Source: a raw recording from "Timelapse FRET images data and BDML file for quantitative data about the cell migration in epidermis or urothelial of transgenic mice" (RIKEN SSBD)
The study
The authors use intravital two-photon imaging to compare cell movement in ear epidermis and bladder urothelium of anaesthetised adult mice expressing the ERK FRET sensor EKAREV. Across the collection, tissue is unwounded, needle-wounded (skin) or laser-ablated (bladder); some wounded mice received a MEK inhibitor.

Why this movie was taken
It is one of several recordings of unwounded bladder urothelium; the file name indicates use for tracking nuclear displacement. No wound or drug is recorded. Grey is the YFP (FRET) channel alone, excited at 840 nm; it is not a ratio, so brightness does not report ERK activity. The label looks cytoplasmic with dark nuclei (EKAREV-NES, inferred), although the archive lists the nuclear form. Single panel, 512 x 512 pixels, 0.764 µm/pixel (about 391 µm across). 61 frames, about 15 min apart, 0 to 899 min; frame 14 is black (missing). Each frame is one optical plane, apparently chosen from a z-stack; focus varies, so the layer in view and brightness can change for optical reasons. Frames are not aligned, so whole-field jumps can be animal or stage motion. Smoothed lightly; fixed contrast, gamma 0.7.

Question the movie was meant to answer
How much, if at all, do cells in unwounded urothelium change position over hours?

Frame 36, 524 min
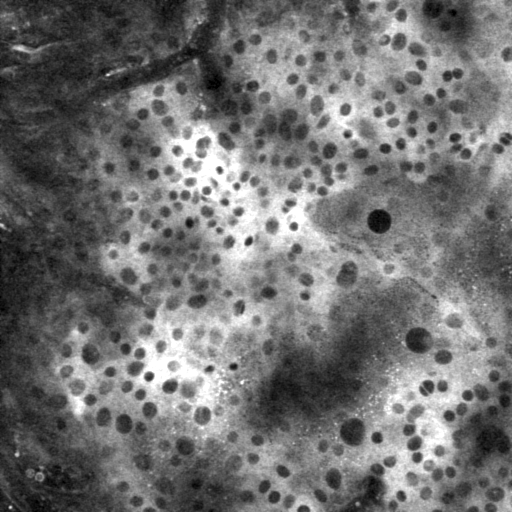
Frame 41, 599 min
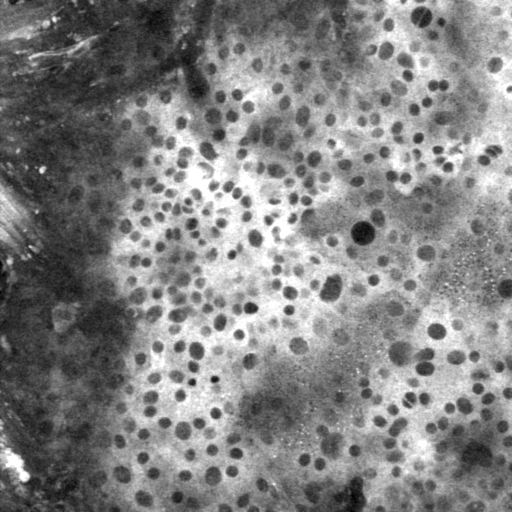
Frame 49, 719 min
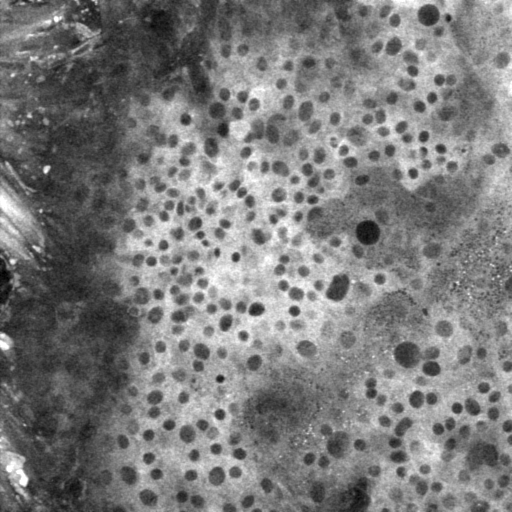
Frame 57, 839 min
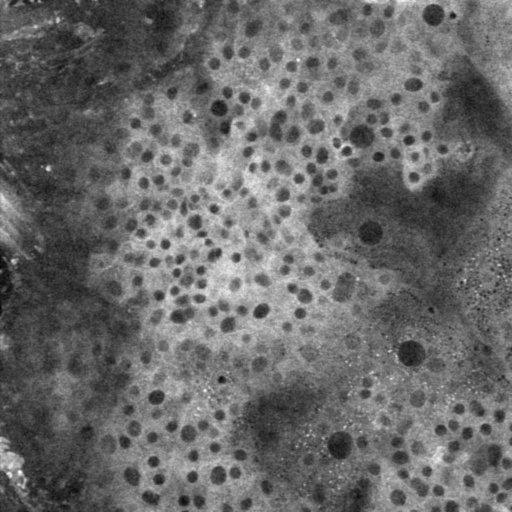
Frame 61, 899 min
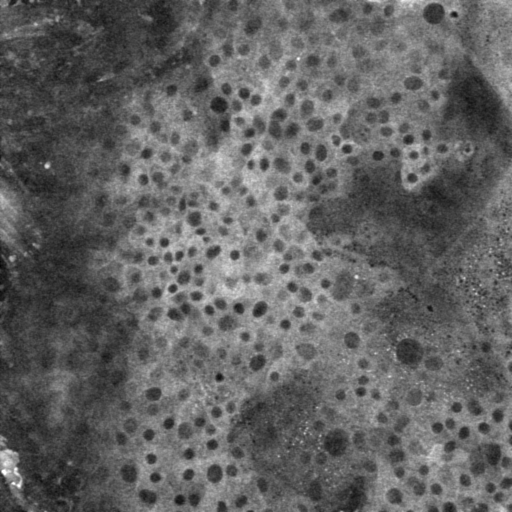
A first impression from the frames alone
Two neighbouring umbrella-cell nuclei lose sensor exclusion close together in time. The round nucleus is the most stable landmark in the movie, strikingly dark until about 839 min. At 869 and 899 min its dark disc is gone, although its cell outline remains. The second large nucleus is clear at 839 and no longer a dark disc at 899. My notes record sensor-filled discs with small dark dots, probably nucleoli, and the second change falling between 884 and 899. Ruptured nuclear envelopes, failed export of the NES sensor, or early death of superficial cells are possible (inference). Two losses close in space and time suggest a local cause such as phototoxicity, pressure or ischaemia, or coordinated shedding. The plane at 869 is clearly deeper, and the oval nucleus also looks paler at 839-899, so depth may exaggerate the effect.

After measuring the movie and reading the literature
Two bladder surface-cell nuclei suddenly fill with sensor
Near the end of a single 15-hour recording of a living mouse bladder, 2 of 37 large nuclei followed filled, each within 15 minutes and about half an hour apart, with a sensor protein that is normally kept out; why they did so was not tested.

No z-stack, DNA label, death label or later frames were available, so the cause is untested, and one movie was testable.

Umbrella cells line the bladder and have large nuclei. Here the ERK sensor sits in the cytoplasm, so each nucleus is a dark disc. The first reader said two discs vanish near the end. In the pixels, 2 of 37 large dark blobs do lose their darkness.

Nucleus A is dark at 854 min and filled at 869: its core triples, 0.081 to 0.263, while its cytoplasm hardly changes, 0.230 to 0.234. It then looks like a disc slightly brighter than its surroundings, with a few dark dots, perhaps nucleoli. Nucleus B, 74 µm away, is dark at 884 min and filled at 899, 0.115 to 0.263.

Each frame is one chosen plane, so focus is the main danger. Across frames 30-61, 22 other blob intervals show comparable jumps to 0.70-0.90, all in less well-matched pairs (0.82-0.94). In the 17 best-matched pairs, 732 nucleus-intervals, only A and B jump. A is filled in three frames and is the largest jump. B rests on one final frame and stays slightly below its cytoplasm, so it is less secure.

The best explanation is failure of the nuclear barrier or of export (inference, about 70%). Death or injury of the cell is a guess: no shrinkage or blebbing was seen. Cytoplasm around A held up between frames 57 and 60 but fell more than around other nuclei between 58 and 60, so some sensor loss remains possible. A's core crept up for about two hours beforehand, suggestive only. Mitosis is unlikely because outline and dots persist. Laser dose, anaesthesia, stretch and natural turnover were not separated.

The reader placed the nuclei in two neighbouring cells. Earlier, shallower frames show a companion large nucleus at B's relative position in the same dim area, with no bright border between in frames 22-25. One frame (7) is unhelpful, and late cytoplasm around B is 1.7 times brighter than around A. I give one binucleate cell about 55%. If true, the half-hour lag suggests each nucleus failed separately.

Three other urothelium movies carry a nuclear sensor and cannot test this. The record has no mention and the paper was not found. The nearest opened papers describe nuclear leakiness in apoptosis (PMC7184752) and ruptures in cultured cells (PMC4962089). What is left as new is a single sighting, in 2 nuclei, in living bladder: a new case of a known kind.

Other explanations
1. Focus or plane choice. A about 3%, B about 12%. For: each frame is one chosen plane; less matched pairs give jumps to 0.70-0.90; small dark granules also occur in umbrella cytoplasm, so B's dots could be granules above or below the nucleus. Against: planes 60 and 61 match (0.95), A is filled for three frames and brighter than its surroundings in 60-61.

2. Two different cells hit by a shared local insult (laser, pressure, ischaemia), about 40%. For: brighter late cytoplasm around B, small-nucleus cells between. Against: shared dim area in frames 22-25; C, D, E, G unaffected.

3. Export (CRM1/Ran/ATP) failure with an intact envelope, about 20%, within the best explanation. For: the sensor is presumably held out by its NES. Against: A fills in 15 min or less, and B is still dark 15-30 min later, which matters only if they share cytoplasm.

4. Transient non-lethal rupture, about 20%, same class. For: known in culture (PMC4962089). Against: no recovery of A in 30 min, too short to exclude.

5. Mitotic envelope breakdown, about 5%. For: fast filling. Against: disc outline and dots persist, no chromosome-like mass.

6. Sensor cleavage or expression change, under 5%: cleavage that removes the NES could let fragments in, but this is untested.

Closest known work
Nearest opened: PMC7184752 (passages), a review of nuclear envelope permeability in apoptosis, including early caspase-independent entry of 104 kDa protein and pore cleavage. Same: cytoplasmic protein entering the nucleus. Differs: no urothelium or binucleate cell in the passages read, and apoptosis is not shown here.

PMC4962089 (opened, passages): spontaneous interphase nuclear ruptures in cultured cells, non-lethal, mean recovery half-times of tens of minutes; 5-10% of wild-type HT-1080 cells rupture. Same: abrupt loss of compartmentation. Differs: culture, NLS reporter leaving, recovery seen.

PMC5112504 (opened, passages): intravital mouse bladder with EKAREV-NES/NLS. Same: tissue and sensor family. Differs: no filling in the passages read.

PMC9617480, PMC8928808, PMC8657813: abstracts only; nuclear rupture mainly in cultured cells.

Left as new: only that it happened to 2 large nuclei in a living, unwounded bladder, 30 min apart. The 10 searches are not exhaustive.

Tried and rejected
- Could projection, averaging or excerpting have produced it? No projection or averaging is recorded: each frame is one plane chosen from a z-stack, lightly smoothed. Smoothing of 0.7 px cannot fill discs about 23 px wide. Plane choice could imitate a loss, and does so in poorly matched pairs; unlikely for A, less firmly excluded for B.
- Equal loss in all umbrella nuclei: rejected (C, D, E, G dark).
- Small-blob extra hits, e.g. (176,273): shift with focus, not counted.
- Cytoplasmic sensor loss: not seen from frame 57 to 60, but possible from 58 to 60.
- Mirror event in the Figure1EF nuclear-sensor movie: looks like focus.
- Same-cell test along the A-B line: favourable in frames 22-25, not in frame 7, opposed by late cytoplasm brightness.
- Labels H and I in a check were not large dark nuclei and were dropped.

